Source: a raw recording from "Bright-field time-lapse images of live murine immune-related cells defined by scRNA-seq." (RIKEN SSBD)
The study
The depositors filmed single live mouse cells in bright field, then isolated each with an automated cell picker and profiled it by single-cell RNA sequencing, which gave its type. One set covers three cell lines (T cell, leukemia, hematopoietic progenitor), apparently imaged as a mixture (inferred from the file name); the other covers primary blood CD4+ T, CD8+ T and B cells.

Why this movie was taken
It is one of many such recordings, collected to pair live-cell images with sequencing-defined types; it was not chosen for any event. This cell was assigned to the T cell line. Greyscale transmitted light, Nikon Ti2-E inverted microscope, 20x objective, one focal plane, no fluorescent marker; brightness is optical contrast and depends on focus. 30 frames, 1 min apart, 0 to 29 min. Single panel, 32 x 32 µm, enlarged fourfold from 100 x 100 pixels (0.08 µm per pixel as shown), so fine detail is limited. Contrast is fixed; no frames were dropped or averaged. The crop appears re-centred on the cell in each frame (inferred), so travel cannot be read. Any other cell in view is of unknown type. No treatment is recorded; medium, temperature and substrate are unknown.

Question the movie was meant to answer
What do the outline, size and internal texture of a T-line cell look like in bright field, and do they change over 29 min?

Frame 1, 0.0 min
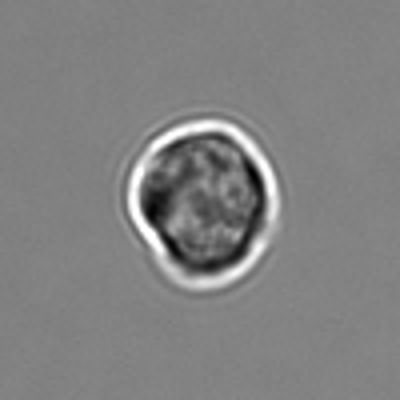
This lone T-line cell is intact and rounded but not at rest in shape. Its cortex, the actomyosin layer beneath the plasma membrane, holds a smooth but slightly angular outline, about 12 by 14 µm including the bright rim, with shallow flattening or indentation on both flanks above a rounded lower lobe. A relaxed cell under even cortical tension would be close to a sphere, so tension is probably uneven here; weak adhesion or a shape change under way could also explain it, and one frame cannot tell these apart.

The size fits a growing lymphoid line, whereas resting mouse T cells are typically only 6–8 µm across. In such lines a large nucleus usually fills most of the cell, leaving a thin shell of cytoplasm with mitochondria and vesicles. The mottled interior, with a dark patch against one flank and a small ring-like body on the opposite side, probably mixes chromatin, nucleoli and organelles, but no nuclear boundary can be assigned without a label.

The continuous refractile rim and lack of blebs argue against overt death, and no cleavage furrow is evident. T cells can polarise and crawl by remodelling actin; the coming half hour tests whether this one reshapes its cortex or rearranges its contents.

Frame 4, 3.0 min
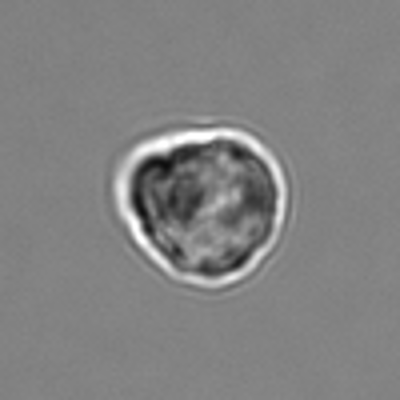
The T-line cell is changing shape within minutes, most likely because its actomyosin cortex keeps redistributing tension. The lower lobe and indented flanks give way to a nearly round outline about 13 µm across at 2 min. By 3 min the cell has a broad shoulder between two flattened flanks, and its long axis, still about 14 µm, now runs crosswise to its first direction. Projected area dips by about a tenth at 2 min and rebounds by about 15% a minute later. Neither growth nor swelling is likely to swing back and forth so fast, so the cell probably drew up into depth, or tilted, and then spread in the plane again.

At 2 min the margin opposite the old indentation also carries a pale crescent with a weak rim, gone a minute later. It could be a brief thin protrusion or bleb, or simply a tilted edge.

The contents rearrange too: coarse dark patches appear at 2 min and disperse, and the small ring-like body cannot be followed. Organelle and nuclear movement could do this, but a weakly attached cell rolling through one focal plane would change both texture and outline. The new shoulder favours some real deformation, yet no stable front or tail shows polarised crawling.

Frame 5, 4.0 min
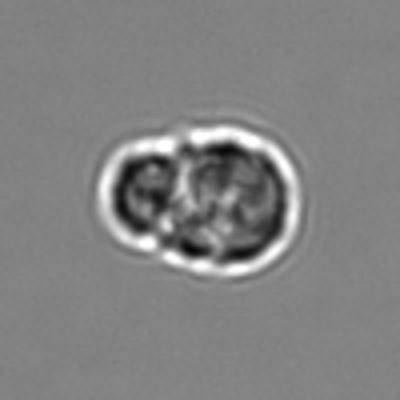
The T-line cell has become two-lobed within a minute, most likely because a band of its actomyosin cortex tightened and pushed cytoplasm into the former shoulder. That shoulder is now a smaller lobe about 6 µm long, set off from the larger body by paired notches. The long axis grows from about 14 to 16.5 µm while the short axis falls only from about 13 to 12.5 µm, so projected area rises by about 15%. A real volume gain that fast is unlikely. The lobe therefore probably also drew on contents that lay above or below the focal plane, or the cell flattened or tipped its long side into view.

A pale band runs between the notches, and the rim is interrupted there. This could be a fold or tight waist, but also the boundary between two touching cells, one previously hidden above or below the other, so the earlier "lone" cell is now uncertain. Unequal cytokinesis seems less likely given the speed and the lack of clear mitotic features beforehand. In other T cells, such waists accompany amoeboid crawling; here, travel cannot be read. Reabsorption of the lobe would favour one deforming cell.

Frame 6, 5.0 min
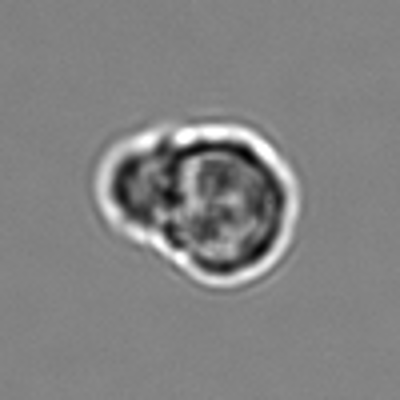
The T-line cell keeps its two-lobed form while the larger body rounds up, probably because cortical tension is evening out there while the waist persists. The body bulges at its lower side, the short axis returns to about 13 µm, and overall length stays near 16 µm. The smaller lobe narrows a little but is not reabsorbed, so this minute looks like slower remodelling after the abrupt constriction. Some cytoplasm may have flowed back into the body, although its rounding could equally reflect tilt.

The waist itself changes unevenly: the upper notch remains, whereas the lower one opens into a smooth concave flank with a nearly continuous rim. That continuity modestly favours one constricted cell. Against it, a dark arc now nearly closes the body off from the lobe, as overlapping cells would show. It could also be a cortical fold or the edge of a nucleus held behind the waist. A persistent lobe would suit a rear uropod, but without readable travel neither end can be called the front.

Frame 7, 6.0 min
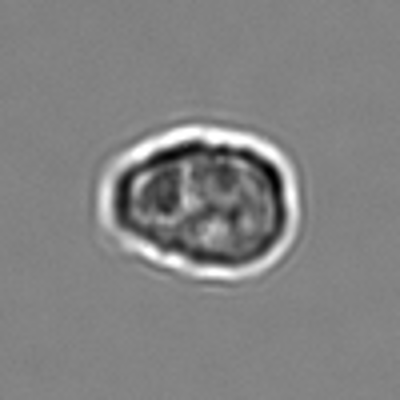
The T-line cell has lost its waist within a minute, most likely because the tightened actomyosin band relaxed and contents spread back through the neck. The two lobes now form one tapered oval, and the rim and the dark margin beneath it run almost unbroken around it. Length stays near 16 µm and width near 12–13 µm, so the neck widened rather than the lobe retracting. The fast reversal favours one deforming cell and makes cytokinesis less likely. Rolling about the long axis could also hide the upper notch.

Inside, the neck has not vanished completely. The dark arc is gone, but a pale line still crosses part of the cell 6–7 µm from the narrow tip, where a pale line has lain since the waist appeared at 4 min. An internal divide thus outlasts the outer notches. A fold, the edge of a nucleus kept out of the lobe, or the contact between two pressed cells would all do this, so an overlapping second cell is weakened by the smooth outline but not excluded. On the tip side of the line lies a dark, roughly 4 µm region, perhaps part of a lobed nucleus or clustered organelles. The cell remains elongated, with no identifiable front.

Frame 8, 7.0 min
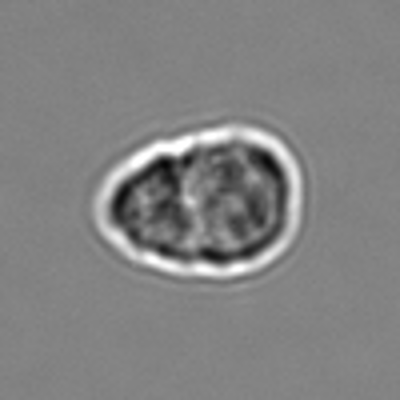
The T-line cell has drawn in one flank again, probably because its actomyosin cortex re-tightened near the former waist, but only partly. A shallow notch returns on the upper flank while the opposite flank fills out from nearly straight to gently convex. The outline is now egg-shaped, about 17 by 12 µm with unchanged projected area, so this looks like a small shift of contents rather than a new full constriction.

Inside, a dark band with a pale line beside it runs from the notch across most of the cell. The pale line is still 6–7 µm from the narrow tip, so this internal divide has now held its place for three minutes while the outer waist came and went. A cortical fold or a cleft in a lobed nucleus could produce it, but so could the contact between two closely pressed cells, including recently divided sisters. The almost continuous outer rim cannot decide between them. The dark region at the narrow end has become mottled, through moving contents or changed focus.

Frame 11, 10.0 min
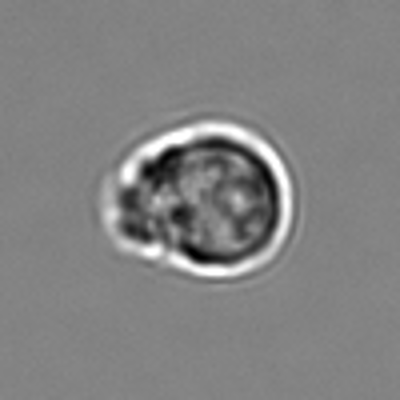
The T-line cell redistributes its contents again, probably through another cycle of cortical tightening and relaxation, and ends with a rounded body and a coarse, granular narrow end. At 8 min the waist deepens and the cell stretches to about 17 µm. By 9 min the small lobe broadens and the notch becomes shallower. By 10 min length falls to about 15.5 µm as the body rounds, so some lobe contents probably moved back, although tilt could also shorten the outline.

The narrow end now loses its strong rim and carries a pale crescent, like the one at 2 min. This suggests a thin protrusion or bleb, or an edge leaving focus. Dark granules gather there, probably organelles, while the smoother body may hold the nucleus. Crawling T cells can concentrate organelles in a rear uropod, but a thin edge could equally be a front.

The pale divide persists at 9 min, then breaks up, modestly favouring a fold or nuclear cleft over a fixed boundary between two cells.

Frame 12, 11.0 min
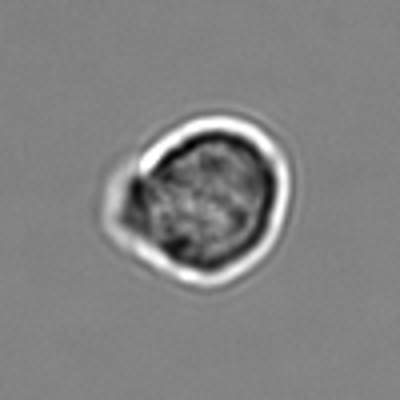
The T-line cell has gathered most of its contents into one rounded body, probably because the waist relaxed and the narrow end emptied into it. The cell shortens slightly to about 15 µm while its width grows from about 12.5 to 13.5 µm. The coarse granules of the narrow end are largely gone, leaving a smooth grey wedge, with one dark clump against the adjoining flank. Some granules may have moved inward, but a focus change or rolling could also hide them.

The pale crescent has lasted a second minute and broadened into a low-contrast cap, and the bright rim stops abruptly at its upper edge. A thin, organelle-poor, actin-driven protrusion would look like this. A bleb or a flattened, retracting tail is also possible. The loss of granules weakens my organelle-filled uropod reading, though without travel this end still cannot be called a front.

No pale divide now crosses the body, which further favours one deforming cell over two.

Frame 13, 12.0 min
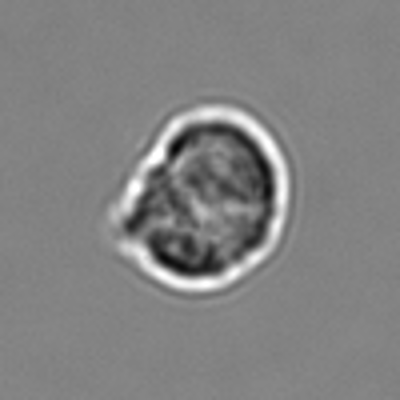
The T-line cell has pulled in most of its thin cap, probably because the cortex retracted there while cytoplasm spread sideways into the lower flank. The broad pale cap shrinks to a faint point about 2 µm wide, where the rim is still broken. Along the flank above it the rim returns, uneven and beaded, as a wrinkled or re-tensioned membrane might look. The lower flank, nearly straight a minute ago, now bulges. The cell loses about 1 µm along the cap's axis and gains slightly more crosswise, so its longest dimension, still between 15 and 16 µm, now lies across the cap's axis; this again looks like redistribution rather than a volume change. Retraction within about two minutes suits a transient protrusion or bleb better than a stable leading edge, though tilt could also bring that rim back into focus.

Granular texture refills the wedge, so its smoothness at 11 min did not last. The dark clump by the lower flank is replaced by a larger dark patch around a pale spot, possibly clustered organelles or vesicles. A short pale arc near the upper flank could mark a nuclear edge or a fold; it does not form a complete divide.

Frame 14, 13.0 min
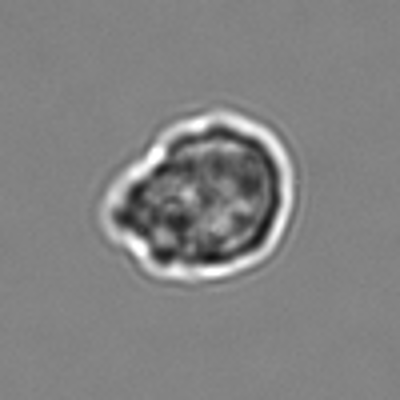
The T-line cell closes and refills its narrow end while drawing in its lower flank, probably because the cortex tightened along that flank and pushed cytoplasm back toward the tip. The flank that bulged at 12 min flattens, and the cell goes from a broad wedge to a blunt-tipped oval about 16 by 13 µm. The gap in the rim is gone: a continuous margin now wraps a small knob holding a dark granule, with shallow indentations on both sides. My earlier view that this end was mainly retracting therefore covers only part of a cycle. A bleb or protrusion regaining its cortex would look like this, as would a tip coming back into focus.

The opposite shoulder becomes slightly angular, so tension also shifts away from the tip. Inside, coarse patches give way to finer mottling, and a pale line runs just inside parts of the margin. It could be the edge of a large nucleus, or merely an optical fringe. No divide crosses the cell.

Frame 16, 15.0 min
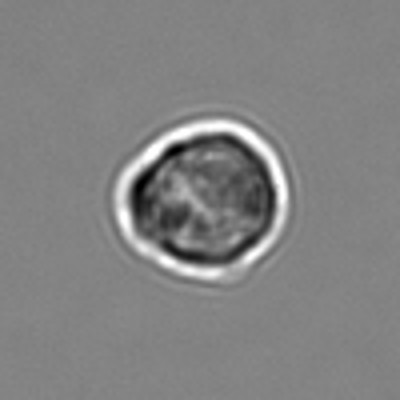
The T-line cell absorbs its knobbed tip and rounds up, probably because cortical tension evens out once the protrusion collapses. The fast step is the first minute: by 14 min the knob is gone, leaving a flattened, beaded margin, and the long axis, now about 15 µm, has swung toward the lower flank. By 15 min the cell is a slightly angular disc of about 14 by 13 µm with a smooth, continuous rim over most of its edge. Its projected area falls modestly, so contents probably moved into depth, although tilting could also foreshorten it.

A faint, thin bulge now interrupts the rim on the lower-right side, away from the old tip, perhaps a new bleb or protrusion.

Coarse granules give way to a smoother interior. A pale diagonal line, present at 14 and 15 min, separates a grey region from dark patches on the old tip's side. With no waist beside it and neither end clearly reaching the margin, it suits a nuclear edge or cleft better than a waist fold or cell boundary.

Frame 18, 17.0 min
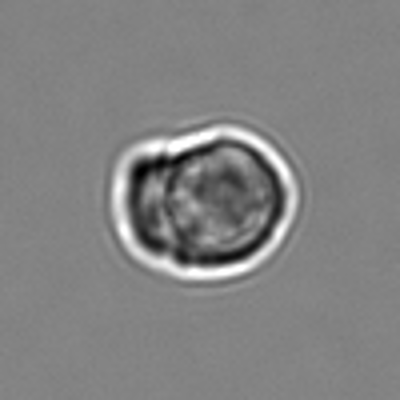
The T-line cell wrinkles and then pinches into two lobes again, most likely because uneven cortical tension concentrates into a new actomyosin band. At 16 min its outline turns polygonal, with several short flat stretches, while length stays near 14 µm. The thin lower-right bulge has gone, so it was brief. The abrupt step follows by 17 min: paired shallow notches set off a broad cap about 4–5 µm long on the old tip's side, and the cell lengthens to about 15 µm.

A dark arc, like that at 5 min, now nearly closes the rounded body off from the cap. A constriction fold at a recurrently contractile site fits the compact, unnotched form at 15 min, but two overlapping cells rolling into side view would also show it, so the two-cell reading is not settled.

Coarse patches at 16 min give way to finer texture, and the diagonal line is lost, so it was not a stable nuclear landmark.

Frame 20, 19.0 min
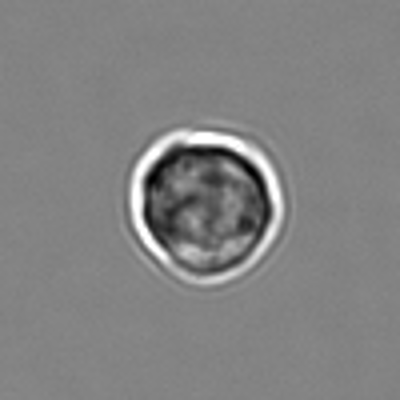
The T-line cell loses its waist and rounds into a compact disc, probably because the contractile band relaxes and the lobe merges with the body while the cell also tips toward end-on. At 18 min the dark arc has gone and the cap has shrunk into a blunt, granular side about 14 µm from the opposite end; only a lower notch with a broken rim remains. By 19 min that notch has closed, and the cell measures about 12 by 12.5 µm, roughly its previous short axis.

Projected area falls by nearly a fifth in two minutes. Such rapid volume loss is unlikely, and simple rounding at constant volume should leave a wider disc unless the cell was flattened before. Rolling therefore probably contributes more than I had allowed, and this view cannot exclude a second cell stacked in depth.

The interior coarsens, and a smooth pale zone appears inside the lower margin, possibly organelle-poor cytoplasm or an out-of-focus lobe.

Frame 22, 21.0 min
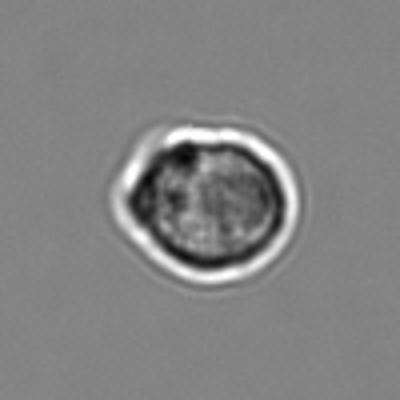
The T-line cell pushes out a rounded knob and takes it back within two minutes, most likely a bleb: pressure from the contracting cortex lifts membrane where its attachment is weak, then new actomyosin pulls it in. At 20 min the knob, about 4 µm across and with a pale centre, stands beside a shallower bulge, separated from it by a sharp indentation. By 21 min both have merged into one blunt corner. The rim is still weak near the former knob, and dark patches lie beneath it, perhaps retracted cortex or crowded organelles. A curled ruffle, or a lobe rolling into view, could look similar. The quick recovery and intact outline favour blebbing in a living cell over progressive death.

The cell also lengthens again to about 14.5 by 12.5 µm, recovering most of the area lost by 19 min, which supports tilt or rounding there over volume loss. Away from the corner, a finely textured grey region may be nucleus, but its boundary is incomplete.

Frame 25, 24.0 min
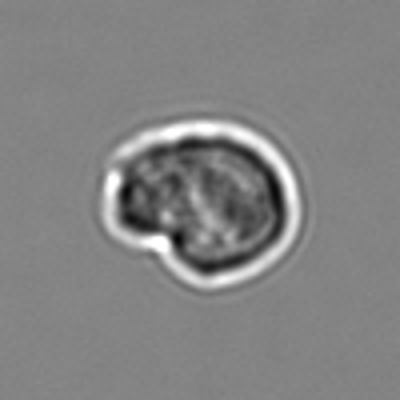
The T-line cell wrinkles, tapers and then folds in sharply along one flank, most likely because uneven actomyosin tension concentrates into a local cortical contraction. At 22 min its outline turns boxy with a beaded upper flank, and by 23 min it tapers into an egg shape with dark granules crowding the narrow end. The abrupt step comes in the last minute: a deep lower notch sets off a lobe about 5 µm long, while the opposite flank becomes smooth and convex. Wrinkling also preceded the pinch at 17 min. Here, the one-sided notch fits a local fold better than the complete contractile band I proposed then, although a lobe bulging beside a fixed point, or rolling, could also produce it.

The uninterrupted upper flank favours one cell. A pale diagonal line now separates granular contents from a smoother grey region on the broad side. It misses the notch, so a nuclear edge is more plausible than a cell boundary. The gap in the lobe's upper rim may mark a weak or defocused edge.

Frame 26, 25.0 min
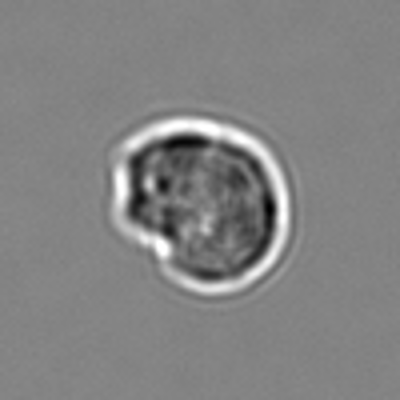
The T-line cell partly draws its lobe back into the body, probably because the cortex shortens around the lobe while tension evens out elsewhere and returns cytoplasm to the main body. Along its previous axis the cell shortens from about 16 to 14.5 µm, and the lobe becomes a stubby, flat-ended shoulder. The cell does not become round, however: its longest dimension is still about 16 µm but now runs obliquely, from the shoulder's corner to the bulging flank beyond the notch, swung by about 30°. Projected area falls by only about 5%, so this looks mainly like redistribution, with some pivoting or tilt.

The notch becomes shallower but survives beside the lobe, unlike the waist that vanished within a minute at 6 min. A persistent local contraction or fold fits, and the opposite flank stays convex, again without the paired notches of a complete band. The rim is faint just on the body side of the notch and still broken at the lobe's upper corner, perhaps where membrane is thin or out of focus.

The pale diagonal line dissolves into fine mottling, weakening my reading of it as a nuclear edge. A compact dark granule beside a bright spot now stands out in the shoulder, possibly a vesicle or organelle.

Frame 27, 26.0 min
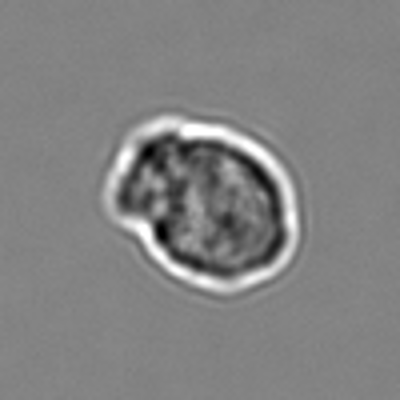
The T-line cell pushes its stubby shoulder out again as a rounded lobe, most likely because its actomyosin cortex tightens around the body and drives cytoplasm through the neck. The cell keeps its oblique long axis and is about 16.5 by 13 µm, barely longer and narrower than a minute ago, with projected area up by only about 4%. The change is therefore mostly local, a re-extension of the lobe by redistributed contents, and the retraction at 25 min was only part of a cycle. The lower notch opens into a smooth concavity with a continuous rim, and the opposite body margin becomes slightly angular.

A small step now breaks the upper flank roughly opposite the notch. This partly revives a contractile band around the neck, which I had set aside for a one-sided fold, although tilt could also expose the step.

Coarse granules fill the lobe and neck, while the body stays finer and grey. Organelles crowding beside a nucleus held in the body would fit, but no nuclear edge is resolved. The lobe's broken corner has closed with a weak rim, through cortex regrowth or refocus.

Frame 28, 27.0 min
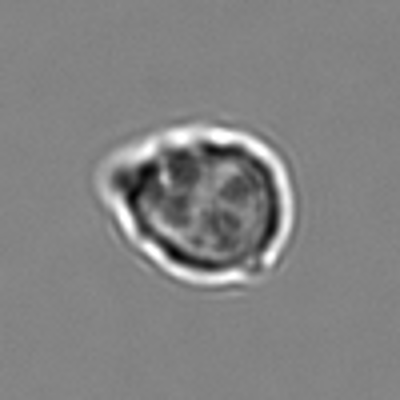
The T-line cell empties most of its lobe into the body and tapers to a small tip, most likely because the neck's cortex relaxes while the lobe's cortex contracts. Within a minute the lower concavity straightens and the broad lobe becomes a pointed end holding one dark granule, much like the knob at 13 min. Length stays near 16 µm and width near 13 µm, so the contents probably spread back through a widened neck. The beaded upper flank would fit membrane wrinkling as that side shortens, although rolling could also remove the notch.

At the pole opposite the tip, the rim now breaks over about 1 µm beside a tiny granule, perhaps an incipient bleb, a fold or a defocused edge.

The lobe's coarse granules give way to several smooth, dark, 1–2 µm patches across the body, with pale lines inside the margin. These could be nucleoli or condensed chromatin in a large nucleus, now better focused, but organelle clusters would look similar. No divide separates tip from body, again favouring one cell.

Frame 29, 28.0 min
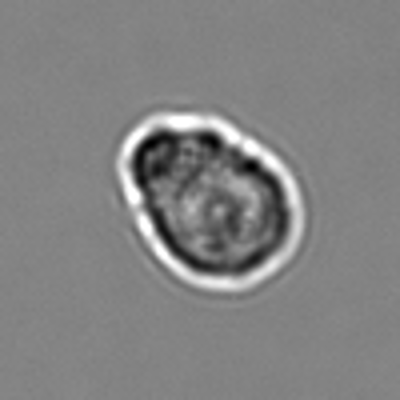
The T-line cell refills its pointed end into a broad, blunt lobe, most likely because the cortex there relaxes while tension around the body pushes cytoplasm back through the neck. Length stays near 16.5 µm and width near 13 µm, and projected area rises by only about 5%, so contents are again mainly redistributed rather than gained. The long axis swings by about 20–25°, back to the direction it had at 26 min. Emptying the lobe toward one corner and then refilling it would do this without rolling, although pivoting may contribute.

Shallow kinks with small rim interruptions now face each other across the neck, and a short dark line runs partway between them. This supports a weak contractile band or fold at that recurrent site, although it does not form a complete divide. The broken rim at the opposite pole has closed, fitting a brief bleb or fold, or refocusing.

Granules and dark clumps occupy the lobe, while the body shows a pale spot within a dark ring. A nucleus with a nucleolus is possible, but the smooth patches at 27 min have gone, weakening my reading of them as nucleoli or condensed chromatin.

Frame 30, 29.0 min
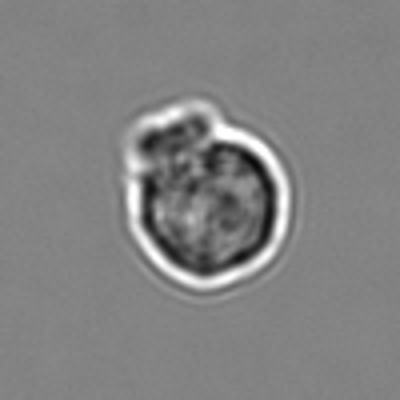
The T-line cell rounds up its body and squeezes the blunt lobe into a short, crowded cap, most likely because the cortex tightens at the recurrent neck and drives part of the lobe's contents back. The body becomes about 13 µm across, slightly pointed opposite the cap, while total length falls from about 16.5 to 15.5 µm; tilt may contribute to the shortening.

The facing kinks of 28 min sharpen into a deep notch on one side, with a pale line running inward, and a broken rim on the other. This strengthens the contractile-band reading, but no divide crosses the neck. The cap, about 6 µm wide, has a weaker, scalloped rim over dark granules, as small blebs or a wrinkled, thin lobe would look. The ringed pale spot is gone, so it was no lasting nucleolar landmark.

Over 29 min, outline and texture changed repeatedly without division or overt death. Projected area ends about a fifth above its starting value, but most of that came in abrupt steps by 4 min, so flattening or tilt explains it better than growth. The lobe has always re-formed on the same side of the body, which argues against free tumbling and for a lasting cell axis. One deforming cell remains likeliest; some rolling and a hidden second cell are not excluded, and crawling was never shown.

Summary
The T-line cell behaved as a mechanically active, unsettled cell with one persistent axis. A tensed actomyosin cortex probably squeezed nearly incompressible cytoplasm between a rounded body and a smaller lobe. It began rounded and slightly angular (0 min), was nearly round at 2 min, and pinched into two lobes at 4 min as its projected area rose. The outer waist relaxed at 6 min and partly returned at 7–9 min, while a pale internal divide recurred at nearly the same distance from the tip from 4 to 9 min. A thin, pale cap formed at 10–11 min and was largely withdrawn by 12 min; a small knob at 13 min was gone by 14 min. The cell was compact at 15 min, pinched at 17 min, and compact again at 19 min. A bleb-like knob came and went at 20–21 min. A deep one-sided notch appeared at 24 min, and the lobe then shortened, re-extended, tapered and refilled through 28 min. At 29 min a crowded, scalloped cap sat on a round body. Each time the lobe re-formed, it lay on the same side of the body, within an arc of about 75°. Most steps took one or two minutes, the limit of one-minute sampling. Neither myosin nor travel was visible, so cortical contraction is inferred, and tilt or rolling may explain part of the change.

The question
Partly answered. The outline is a bright refractile rim, locally weak or broken, mostly 12.5–17 µm across, that varies between round (2, 19 min; nearly so at 15 min), egg-shaped (7, 23 min), two-lobed (4, 17, 29 min) and notched (24 min). Projected area rose by about 30% from 2 to 4 min, fell by nearly a fifth from 17 to 19 min, mostly recovered by 21 min, and ended about a fifth above its start. Such fast swings suit flattening, rounding or tilt better than growth; volume cannot be measured. Texture is mottled, and most detail is replaced within one minute: even after the best alignment, neighbouring frames resemble each other little more than frames 12 min apart. Another T-line cell that stayed nearly round lost its detail just as fast, so this turnover does not depend on the large shape changes; one unlabelled focal plane mixes organelle movement with rolling and focus. One cell cannot represent the line: of three others examined, one also notched and lobed, while two stayed closer to round. None showed the long tail and thin veil of a strongly elongated leukemia cell from the same set.

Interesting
1. Constriction recurs between body and lobe (4, 7–8, 17, 28–29 min). It may be a repeatedly contractile zone, perhaps behind a nucleus too stiff to pass. I am moderately sure that it recurs at one cell pole, because the lobe keeps its side, whereas bulges on the other lobed T-line cell wander more; less sure that it is the same patch of cortex, since rolling about the long axis would not show. Imaging labelled myosin and DNA in 3D, with and without blebbistatin, would test this; it would also reveal a hidden second cell or sister.

2. Granules often crowd the lobe (12, 23, 26, 27 min) while the body looks finer. In chemokine-polarised mouse T cells, endo-lysosomes gather at the uropod and support myosin II activity (PMC13503823), so this could be a uropod-like polarity without demonstrated crawling. Confidence is low to moderate, since the lobe is sometimes no coarser than the body (9, 11, 14 min). Lysosomal, mitochondrial and nuclear dyes, uropod markers such as phosphorylated ERM proteins, and uncropped tracking would test it.

3. Weak-rimmed bulges form and vanish within minutes (10–14, 20–21 min), and scalloping ends the movie. Reversible blebbing is plausible, with low to moderate confidence. In Arp3-depleted mouse cytotoxic T cells, blebs about 3 µm wide expand in about 19 s and retract in about 32 s (PMC7028084). The 20-min knob could be such an event, but the broad cap at 10–11 min lasted longer and may be a thin protrusion or a retracting lobe. Early stress is not excluded. Membrane and F-actin reporters at seconds per frame, plus annexin V and longer filming, would separate blebs, ruffles and dying.

